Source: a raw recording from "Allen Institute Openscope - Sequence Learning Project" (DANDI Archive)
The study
Head-fixed mice on a running wheel passively watch three 2 s greyscale natural movie clips (A, B, C) while two-photon microscopy images four visual cortical areas at two depths each. Random-order sessions come before and after training on a fixed A-B-C sequence. The study asks whether cortical neurons come to predict a learned sequence, and whether this is common to several areas.

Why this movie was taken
It is one of many routine recordings, a one-minute excerpt 20 min into a random-order session with three earlier training sessions on record; it was not chosen for its content. Awake male mouse 683238, 108 days, Cux2-CreERT2;Camk2a-tTA;Ai93: GCaMP6f in upper-layer excitatory neurons, brighter when a cell fires. Primary visual cortex (V1), one plane 157 µm deep. Left: fluorescence. Right: same field as dF/F against each pixel's median in this clip, 0% black to +32% white; flickering speckle is noise. 1.21 µm per pixel; about 0.42 s per frame, each averaging 4 raw frames, so brief events are blurred. Smoothed; motion-corrected by the authors. Clip A is on at 0 s; then every 2 s from 0.8 s: C B B C grey C B grey B A B B A C grey A C B B C grey C C C B B grey B C C. Running speed is 0 throughout.

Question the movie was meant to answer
Which cells, if any, change brightness, when, and is there any relation to the clips or grey screen?

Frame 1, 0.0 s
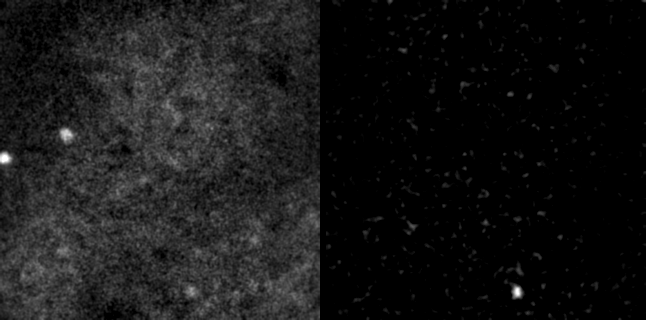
This plane lies in upper layer 2/3 of V1, where excitatory pyramidal neurons combine thalamus-driven input relayed through layer 4 with local recurrent and feedback input. When one of these neurons fires, calcium enters through voltage-gated channels and binds GCaMP6f, so its soma brightens within tens to hundreds of milliseconds and dims as calcium is cleared. Firing here is typically sparse, and each cell prefers particular local features, so a natural clip should engage only a few neurons at any moment. The experiment asks whether experience of A-B-C adds prediction to these sensory responses; random order helps separate a response to a clip from one to its expected position.

At this moment, with clip A on and the mouse still, the population is mostly quiet. One neuron low in the field is clearly active, its compact soma standing well above its own median, with weaker signal beside it that may be a process or noise. Clip A may be driving it, but spontaneous firing is equally possible from one frame. Two much brighter somata at the opposite flank show no dF/F rise, so they are near their usual level; high indicator expression or persistently raised calcium could explain them. The diffuse glow is probably neuropil, and the dark gaps probably vessels or unlabelled cell bodies.

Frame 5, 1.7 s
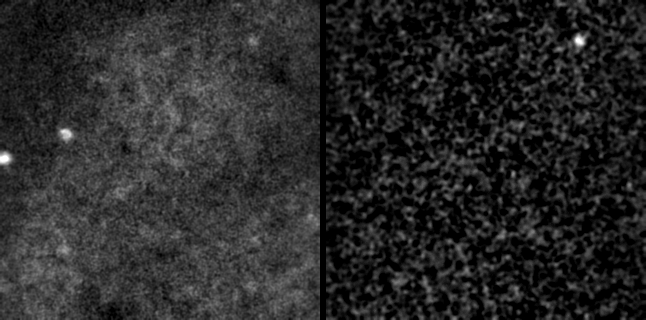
Activity has passed from one neuron to another while clip A gave way to clip C. The low neuron's signal collapsed by 0.4 s, still during A, leaving only a faint trace at 0.8 s. That suggests a brief burst that ended before the switch, with GCaMP6f releasing calcium as the cell cleared it. A second neuron, near an upper corner of the field, shows no clear rise at 1.3 s but stands out sharply at 1.7 s. Its firing comes well after C's onset at 0.8 s, so a feature within the clip could have driven it better than the transition itself, though spontaneous firing remains possible until C repeats.

The surrounding tissue also brightens across the whole plane after C begins. Summed calcium in neuropil axons and dendrites could cause this, but so could stray screen light. The labelled structures stay equally sharp and in place, so a focus shift is unlikely. The two persistently bright somata show no distinct transient.

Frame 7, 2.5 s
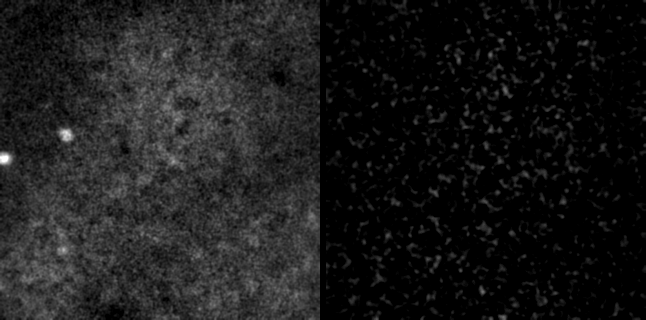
The second neuron's activity has ended while clip C is still playing, so its firing was brief and did not last through the clip. Its soma has fallen back into the noise by 2.1 s, one frame after its peak, and stays there at 2.5 s. GCaMP6f is known to lose much of its signal within a few hundred milliseconds after a few spikes, so a short burst fits, perhaps tied to one passage of C.

The glow across the plane also falls at 2.1 s and again at 2.5 s with no change of clip. Neuropil activity might be subsiding as responses to C adapt, or the screen may have darkened within the clip. Dark, cell-sized gaps near the centre, probably weakly labelled somata or nuclei, now look clearer, but the underlying structure is no sharper than before. The lower background therefore exposes them, and a depth shift need not explain the neuron's disappearance. The two bright somata stay bright, with no transient.

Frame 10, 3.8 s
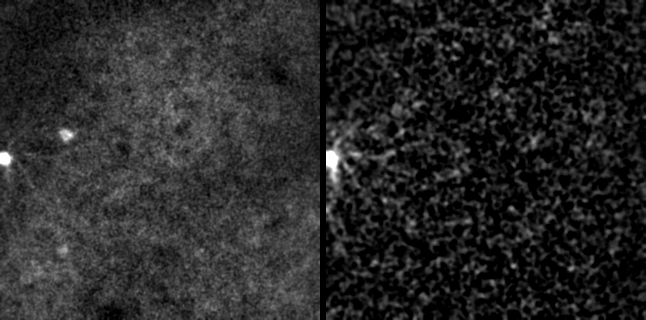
One of the two persistently bright neurons, the one cut by the edge of the field, begins firing strongly soon after C gives way to B at 2.8 s. Its soma is at baseline at 2.9 s, jumps by 3.4 s and is still high at 3.8 s, outlasting the earlier bursts. Fine processes now radiate from it, probably dendrites filling with calcium as spikes propagate back into them. This shows that its indicator was not saturated and that the cell can still respond; its bright companion shows no clear rise. B may drive it, and the repeat of B at 4.8 s will test that.

Just before, a different neuron in the upper corner of that same flank flashed in the 2.9 s frame alone, too close to the switch to assign to C or B.

The whole plane brightens again by 3.4 s, as it did after C began. This recurrence favours a visually driven neuropil response or screen light over a focus shift, since the central structures keep their sharpness even as the raised background makes the dark gaps look softer.

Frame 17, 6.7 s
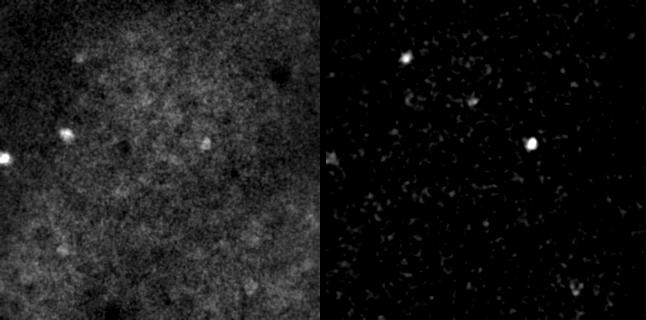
The same cells fire in the same order during both showings of B, the first good evidence here that the clip itself drives them. A neuron right of centre is silent 1.0 s into the first B, peaks near 1.4 s and is nearly quiet by 5.0 s, then peaks again near 1.5 s into the second B. A neuron in the upper flank follows late in both showings, as does a weaker cell at about 1.8-1.9 s. Each probably responds when its preferred feature crosses its receptive field, though two repeats cannot exclude chance or show prediction.

The edge neuron fails the test: it decays from 3.8 s and shows only a faint signal at 5.9 s, so its large burst was probably spontaneous or state-dependent. Two other cells flash at 5.0 s just after B restarts, and one in the opposite lower flank at 6.3 s, without matching earlier responses.

The plane-wide glow also rises mid-clip and falls late in both Bs, making stimulus-locked neuropil or screen light likelier than random focus drift.

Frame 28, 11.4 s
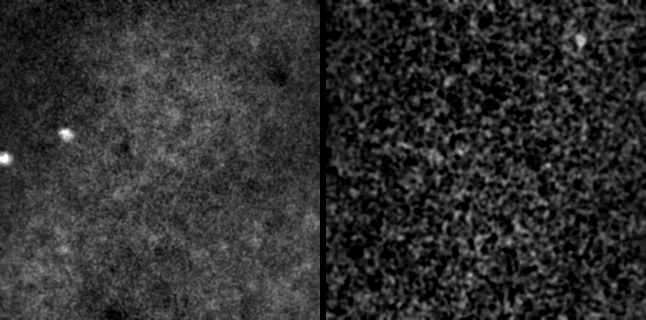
The neurons that fired to B have fallen silent, and clip C, on from 6.8 s, recruits a different set, as expected if each cell responds to particular features. By 7.6 s the right-of-centre B neuron is back in the noise, while the upper-corner neuron and another near the top of the opposite flank stand out, 0.8 s into C. The upper-corner neuron is the one that fired 0.9 s into the first C; its partner was silent then. By 8.4 s both have faded and a lower-flank neuron is bright; its faint signal late in B suggests it is not exclusive to C.

Grey, from 8.8 s, leaves the population quiet, with no distinct soma active at 9.3, 9.7 or 10.5 s. When C returns at 10.8 s, the upper-corner neuron brightens again by 11.4 s, more weakly but at a similar time into the clip. It has now answered all three Cs, after A, B and grey, so C probably drives it.

The plane-wide glow is high early in both Cs and low for most of grey, strengthening its link to the stimulus. Its slight rise by 10.5 s, before C, hints at ongoing neuropil activity. Screen light remains possible.

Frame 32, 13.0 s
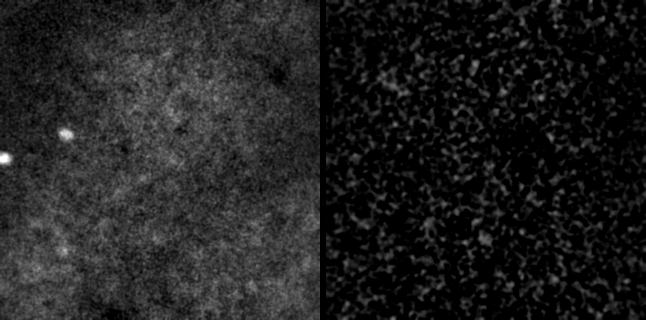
Clip C draws a brief, shifting set of neurons into activity about 1 s after its onset, and the population is quiet again before it ends. The upper-corner neuron stays active at 11.8 s and is lost in the noise by 12.2 s. Its firing, again 0.6-1.0 s into C, strengthens the case that the clip drives it.

Two others join at 11.8 s: a strongly active neuron low near the midline and one in the flank below the persistently bright pair. The first vanishes within one frame, while the second leaves a faint trace at 12.2 s, as a right-flank neuron brightens. None of these three was clearly active at this point in earlier Cs, so they may be unreliable responders, common in V1, or firing spontaneously.

The plane-wide glow is highest early in this C and sinks only modestly before the clip ends, unlike the steep fall in the first C. Labelled structures keep their sharpness, so a depth shift is unlikely. At 13.0 s, 0.2 s into B, no soma stands out strongly; the earlier B responders peaked much later, so their test is still ahead.

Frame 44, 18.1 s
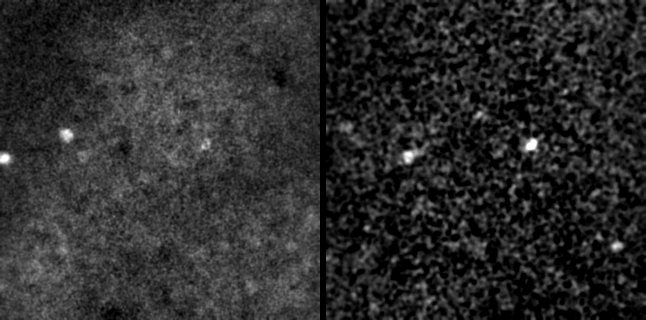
The right-of-centre neuron has now answered two more showings of B, one after C and one after grey. In the third B it is weak but distinct at 14.3 s, 1.5 s into the clip, about a quarter of its size in the first two Bs. The upper-flank late responder lights with it and is still faint at 14.7 s, and the lower-flank cell that fired 1.5 s into the second B joins at 14.3 s. In the fourth B the right-of-centre neuron is silent at 0.4 s and fires strongly at 18.1 s, 1.3 s in. The same timing in a new context favours a visual feature within B over an expected sequence position, and the varying size shows ordinary trial-to-trial variability. Its soma shows as a ring, as expected when GCaMP6f fills the cytoplasm but not the nucleus.

A neuron beside the bright pair fires with it at 18.1 s, as does one in the lower right flank that was already rising at 17.7 s. The latter also fired 0.7 s into the second B, so it may prefer an earlier moment of the clip.

Grey leaves the population quiet. The plane-wide glow is lowest late in B, then rises during unchanging grey by 16.4 s, so screen light alone cannot easily explain it; ongoing neuropil activity is likelier.

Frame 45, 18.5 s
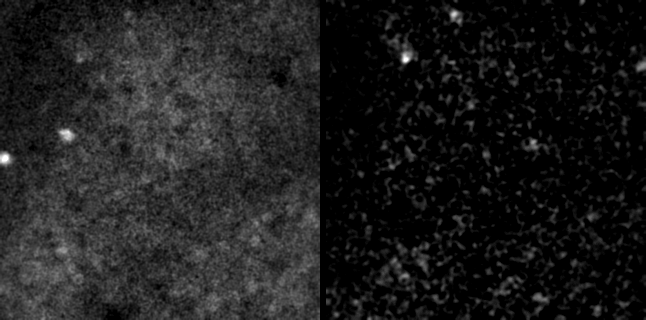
Clip B's late responders now take over from its mid-clip ones, as in earlier Bs. The right-of-centre neuron drops from its 18.1 s peak to a faint ring in one frame, and the cell beside the bright pair and the lower-flank cell return to the noise, as expected if their bursts have ended and calcium is being cleared. Two somata in the upper flank, quiet at 18.1 s, light up 1.7 s into B. The stronger is the neuron that fired late in all three previous Bs, so its timing survives a preceding grey screen, favouring a late feature of B over sequence position. A weaker cell at the opposite edge also brightens.

The plane-wide glow again falls late in B. The tissue loses nearly the same amount where it is dim as where it is bright, whereas a fall in calcium should cost well-labelled tissue more. That points to an additive component, such as screen light, though falling neuropil activity could still contribute.

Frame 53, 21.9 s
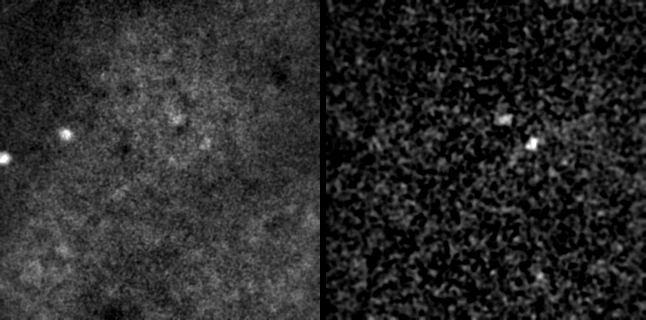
Clip A draws its own sparse response before B re-engages a familiar cell. At 18.9 s, about 0.1 s into A, an upper-field neuron is strongly active with weaker cells in the right flank, lower left and at the bottom edge. This is so soon after the switch that the end of B may have driven them. All are silent by 19.8 s. An upper-right neuron then fires alone at 20.2 s and is still lit at 20.6 s, 1.4-1.8 s into A. The low neuron active at 0 s, about 1.2 s into the previous A, does not return at 19.8 or 20.2 s, so that burst was probably spontaneous or unreliable.

The right-of-centre neuron is silent at 21.5 s, then fires 1.1 s into B, beside a second active cell. Having now followed C, B, grey and A, its response favours a feature of B over its predecessor. It was already rising 1.1 s into the second B too, so following A, the trained order, does not make it visibly earlier.

The plane-wide glow bottoms mid-A, so it varies with clip content, not simply with clip versus grey.

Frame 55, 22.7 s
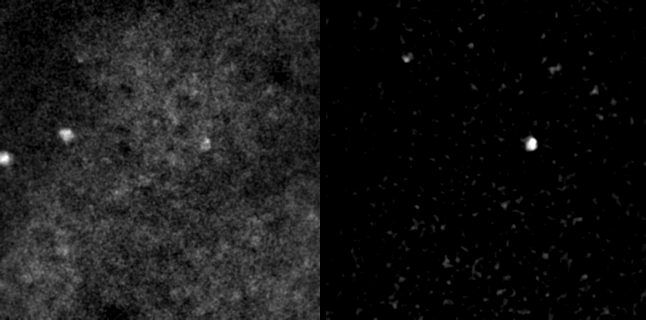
The right-of-centre neuron builds to its strongest response in this B at 22.3 s, 1.5 s into the clip, and is still clearly active at 1.9 s. Its peak matches those of the first two Bs in size and time, and those followed C and B. A coming before, the trained order, therefore gave no visible boost here, though one trial cannot exclude a small one. The response is more than twice that of the previous B, where it was already a faint ring by 1.7 s, so it probably fired more spikes this time. Ordinary trial-to-trial variability is enough to explain that.

Its companion falls silent by 22.3 s, when an upper-flank neuron appears, weaker but still visible at 22.7 s. This is probably B's late responder, keeping its place in the order after A as well.

The plane-wide glow again drops late in B, while the active soma stays bright, so these cells' firing is separable from that background.

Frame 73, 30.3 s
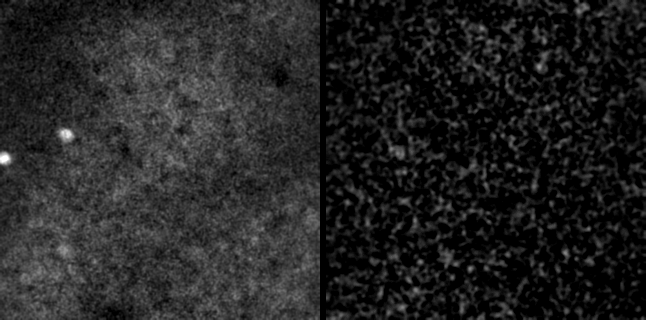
Clip C re-engages the same trio it recruited earlier, the clearest sign yet that it drives several cells together. The upper-corner neuron leads at 27.3 s, 0.5 s into C, and by 27.8 s the strongly active one low near the midline and the one below the bright pair have joined it, as at 11.8 s. That makes spontaneous firing of the latter two less likely. C followed grey then and A now, so nearby moments in the clip explain them better than the preceding stimulus.

Before that, the right-of-centre neuron is strongly active 1.2-1.6 s into B, after B itself, so it does not need A beforehand. The upper-flank late responder fires strongly with it at 24.4 s, 1.6 s in, and both are nearly lost 0.4 s into A. At 26.5 s an upper-right neuron fires alone, 1.7 s into A, probably the one active then in the previous A.

Grey stays almost quiet: a weak soma beside the bright pair at 29.9 s leaves only a trace at 30.3 s. The plane-wide glow is again low late in A, then rises during unchanging grey, as before, which screen light alone cannot easily explain.

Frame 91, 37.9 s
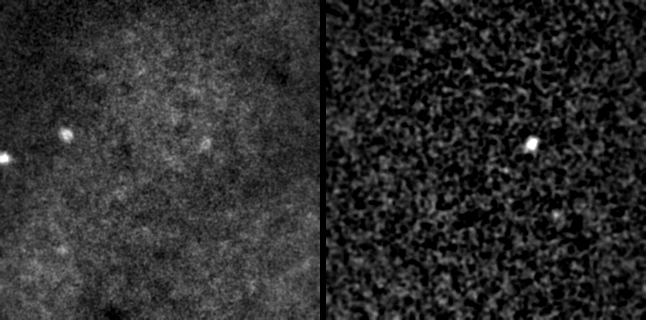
Clips A, C and B each re-engage their own cells in turn, with the right-of-centre neuron carrying both showings of B. During A, cells at the right edge and lower left fire at 0.8 s. The upper-right late-A neuron then rises from 32.0 s, peaks very strongly at 32.4 s and is still lit as A ends, now after grey. Two others, near the top and at the bottom edge, flash with it at 32.4 s.

C's trio follows at 33.7 s, 0.9 s in: the upper-corner neuron is strong, the low neuron and an adjacent cell are active, and the one below the bright pair is rising. By 34.1 s mostly the last remains, so the trio again ends in the same order.

In the first B, a neuron between the late-A cell and C's upper-corner cell fires strongly 1.0 s in, with at most a faint precedent. The right-of-centre neuron is silent at 0.5 s, peaks at 1.4 s and is still strong at 1.8 s (36.6 s). It has almost faded by 37.0 s, starts rising again by 37.4 s and is bright 1.1 s into the second B (37.9 s), so this is a fresh burst. B's upper-flank responder is not seen in the first B, so it is less reliable.

The plane-wide glow drops late in B and rises again in the next B, while the active soma stands out at both times.

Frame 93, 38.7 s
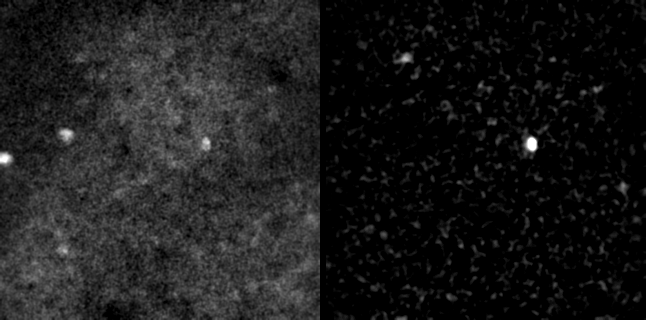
The right-of-centre neuron completes another full response to B, peaking 1.5 s into the clip at 38.3 s, the same moment as in most earlier showings. This is its largest peak so far, though only slightly above the first two. It has about half that signal at 38.7 s, 1.9 s into B, as in other large responses. A preceding B therefore neither shifts the peak nor shrinks it, so immediate repetition causes no obvious adaptation here. The late signal may partly be GCaMP6f decaying after a large burst.

At 38.7 s an upper-flank neuron also appears, at most a faint trace at 38.3 s. It is probably B's late responder, again firing after the mid-clip cell has peaked. A weak companion from 37.9 s has gone, and a faint right-flank signal is too weak to assign.

The plane-wide glow falls sharply late in B once more, while both somata stay above it.

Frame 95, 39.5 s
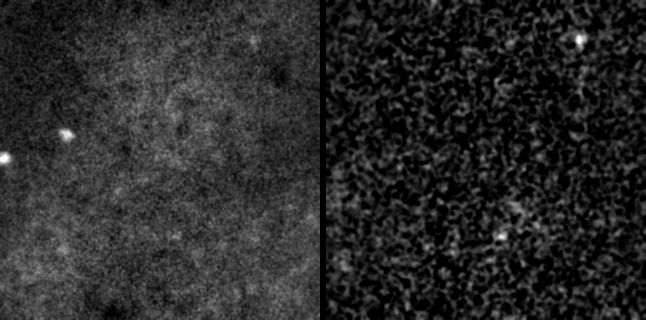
The population switches from B's ensemble to C's within about 0.8 s. The right-of-centre B neuron drops to a weak, irregular signal at 39.1 s, 0.3 s into C, and is lost in the noise by 39.5 s. That fits firing that ended around the switch, followed by calcium clearance, so part of its late-B brightness was probably decay. A small patch touching it at 39.1 s could be a process or a neighbouring cell. B's upper-flank late responder is also gone by then.

At 39.5 s, 0.7 s into C, the upper-corner neuron fires with a weaker cell low near the midline, probably two of C's trio. C follows B here, whereas it followed grey and A in the trio's earlier showings, so this further favours a feature of C over its predecessor. The third member, below the bright pair, shows no distinct rise yet.

The plane-wide glow rises by 39.1 s, as after earlier C onsets, while the active somata remain few.

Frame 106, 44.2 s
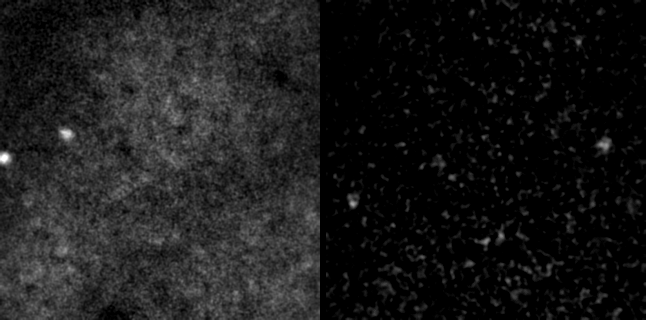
Clip C again recruits cells in steps, around a quiet grey interval. The upper-corner neuron fires 0.7 s into C after B, then 0.5 s into C after grey (43.3 s), so this early response survives a change of predecessor. The cell below the bright pair follows at 1.2 s (40.0 s) and, more strongly, at 1.0 s (43.8 s), completing the trio both times. A right-flank neuron comes last, at 1.6 s and again at 1.4 s (44.2 s), probably the cell seen 1.4 s into C at 12.2 s. It therefore looks like a late-C responder, the counterpart of B's upper-flank cell.

Low in the field, two neighbouring neurons must be separated. The trio's own low neuron fired at 39.5 s and again at 43.8 s. The strong cell at 43.3 s lies just beside it, about 20 µm away, and was silent in the previous C, so it is an occasional early responder. Both leave faint signals at 44.2 s.

No soma stands out at 41.2, 42.1 or 42.5 s in grey. The plane-wide glow nevertheless rises during grey, before C returns, and falls late in both Cs.

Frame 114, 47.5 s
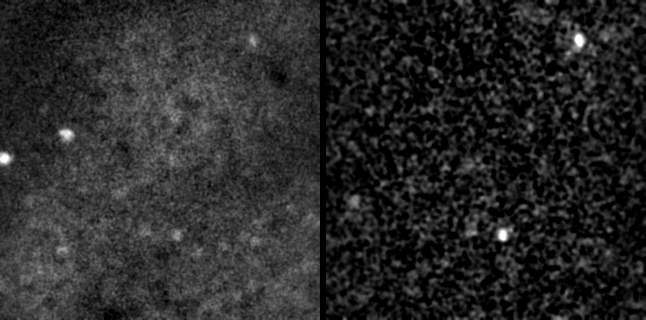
Three showings of C in a row reveal an ordered ensemble that repetition does not silence. The upper-corner neuron leads 0.6 s into the second C and is still active at 1.1 s (45.9 s), when the strong low neuron and the cell below the bright pair peak. The right-flank neuron follows at 1.5 s (46.3 s), its third late response in a row, while the trio wanes. In the third C the upper-corner and low neurons are strongly active again at 0.7 s, with a faint start below the bright pair. All had returned to noise by 47.1 s, so these are fresh bursts, each probably triggered by a passing feature. Relative timing varies slightly, but sampling is coarse.

The low neuron's neighbour, strong early in the previous C, appears weakly at 45.4 s, before the low neuron fires, which supports a separate early-C cell; it is silent in the third C, so it is unreliable. A bottom-flank cell fires alone 0.3 s into the third C. It did so weakly 0.2 s into the second C and strongly 0.2 s into a B (5.0 s), so it may respond to the change of clip itself.

The plane-wide glow again rises early and falls late.

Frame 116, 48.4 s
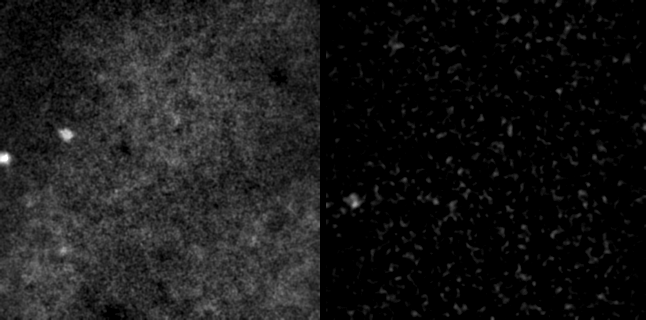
The third consecutive C runs through its trio in sequence, so two immediate repeats have not silenced these neurons. The cell below the bright pair, only faintly active at 47.5 s, fires at 48.0 s, 1.2 s into C, close to its peak time in the previous C and about twice as strongly. By then the upper-corner neuron has dropped to a faint trace, as expected if its burst has ended and calcium is clearing, while the low neuron is still active, only a little below its 47.5 s level. By 48.4 s only a small remnant is left below the pair. The trio is therefore better seen as staggered responders, probably tuned to successive moments of C, than as a synchronous group.

The right-flank late responder, active in the last three Cs, shows no distinct soma 1.6 s into this one. Adaptation to repetition is possible, but so is unreliable firing.

The plane-wide glow falls steeply late in C again. Tissue structure is no sharper than before, so falling neuropil activity or screen light explains it better than a depth shift.

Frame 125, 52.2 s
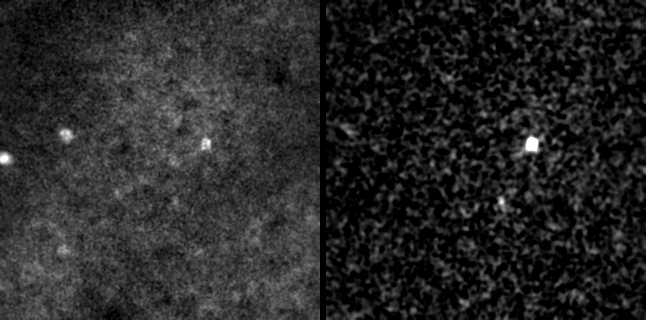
After three Cs, B re-engages its own ensemble and then does so again on immediate repetition. The right-of-centre neuron is silent at B's onset (48.8 s) and still at 0.8 s, fires strongly by 1.3 s and is as strong at 1.7 s (50.5 s), when the upper-flank late responder joins it. Both therefore keep their late timing after a run of C, which favours tuning to features of B over sequence position.

As B restarts, the right-of-centre cell drops to a trace at 50.9 s and is nearly lost in the noise by 51.3 s. Its strong signal 1.4 s into the second B (52.2 s) is therefore a fresh burst, not leftover calcium, and its soma again shows a ring. A weaker cell below it joins in, without a clear precedent. The upper-flank cell is not distinct at 52.2 s, consistent with its usual later place in the order.

The plane-wide glow is low as each B starts, recovers by 0.5-0.8 s, and falls late in the first B, so it still follows the clip.

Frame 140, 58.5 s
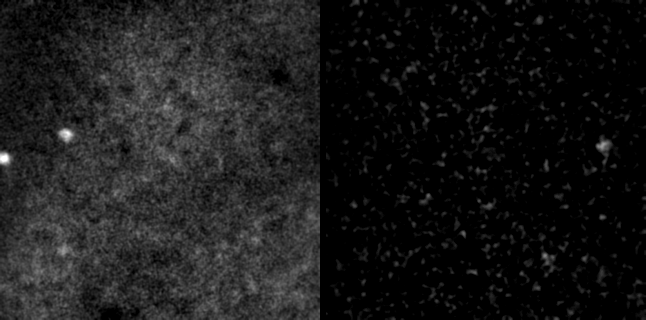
Clip-locked firing resumes after a grey screen that, unusually, was not quiet. At 53.0 s, 0.2 s after B ended, an upper-field neuron is active with weaker cells in the right flank and at the bottom edge. These are three of the cells that fired just after B gave way to A at 18.9 s, so the end of B may drive them. They were silent after most other Bs, however, and were also active together late in A at 32.4 s, so they may instead be a loosely coupled group. A right-edge neuron then fires very strongly at 54.3 s, 1.5 s into unchanging grey; it last fired clearly 0.8 s into A at 31.6 s, so spontaneous or state-dependent input is likelier.

When B returns, the right-of-centre neuron is silent at 0.7 s and strong at 1.6 s (56.4 s), with the upper-flank responder. Its drop to a trace 0.4 s into C fits calcium clearance. C's trio then fires together at 57.6 s, 0.8 s in, with only its below-pair member still strong at 58.1 s. At 58.5 s, 1.7 s into C, a right-flank neuron is weakly active, probably C's late responder. Its absence from the third consecutive C may therefore have been unreliability or a reversible adaptation.

The plane-wide glow is again low late in C.

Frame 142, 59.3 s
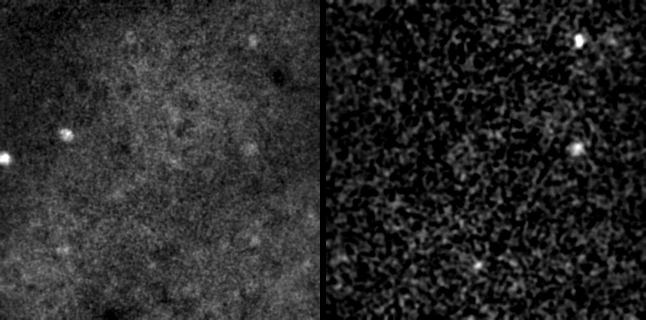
Clip C, restarted at 58.8 s, begins recruiting its ensemble again straight after another C. The right-flank late responder has returned to the noise by 58.9 s, so its burst ended around the switch; faint patches in the opposite upper flank are gone a frame later and are too weak to assign. By 59.3 s, 0.5 s into C, the upper-corner neuron fires strongly, its usual early moment. A smaller cell low in the field is also active, but it lies well below both the trio's low neuron and that neuron's early-C neighbour, so it has no clear precedent. The low neuron itself is not yet active, as expected from its later place in the order. Another strongly active cell lies beside the late responder but is distinct from it, and I cannot match it confidently to an earlier C response.

The plane-wide glow rises with the restart while the central dark gaps stay visible, which favours neuropil or screen light over a depth shift here.

Across the minute, a few neurons followed particular moments of B or C whatever came before, consistent with feature tuning; these few trials cannot establish or exclude prediction.

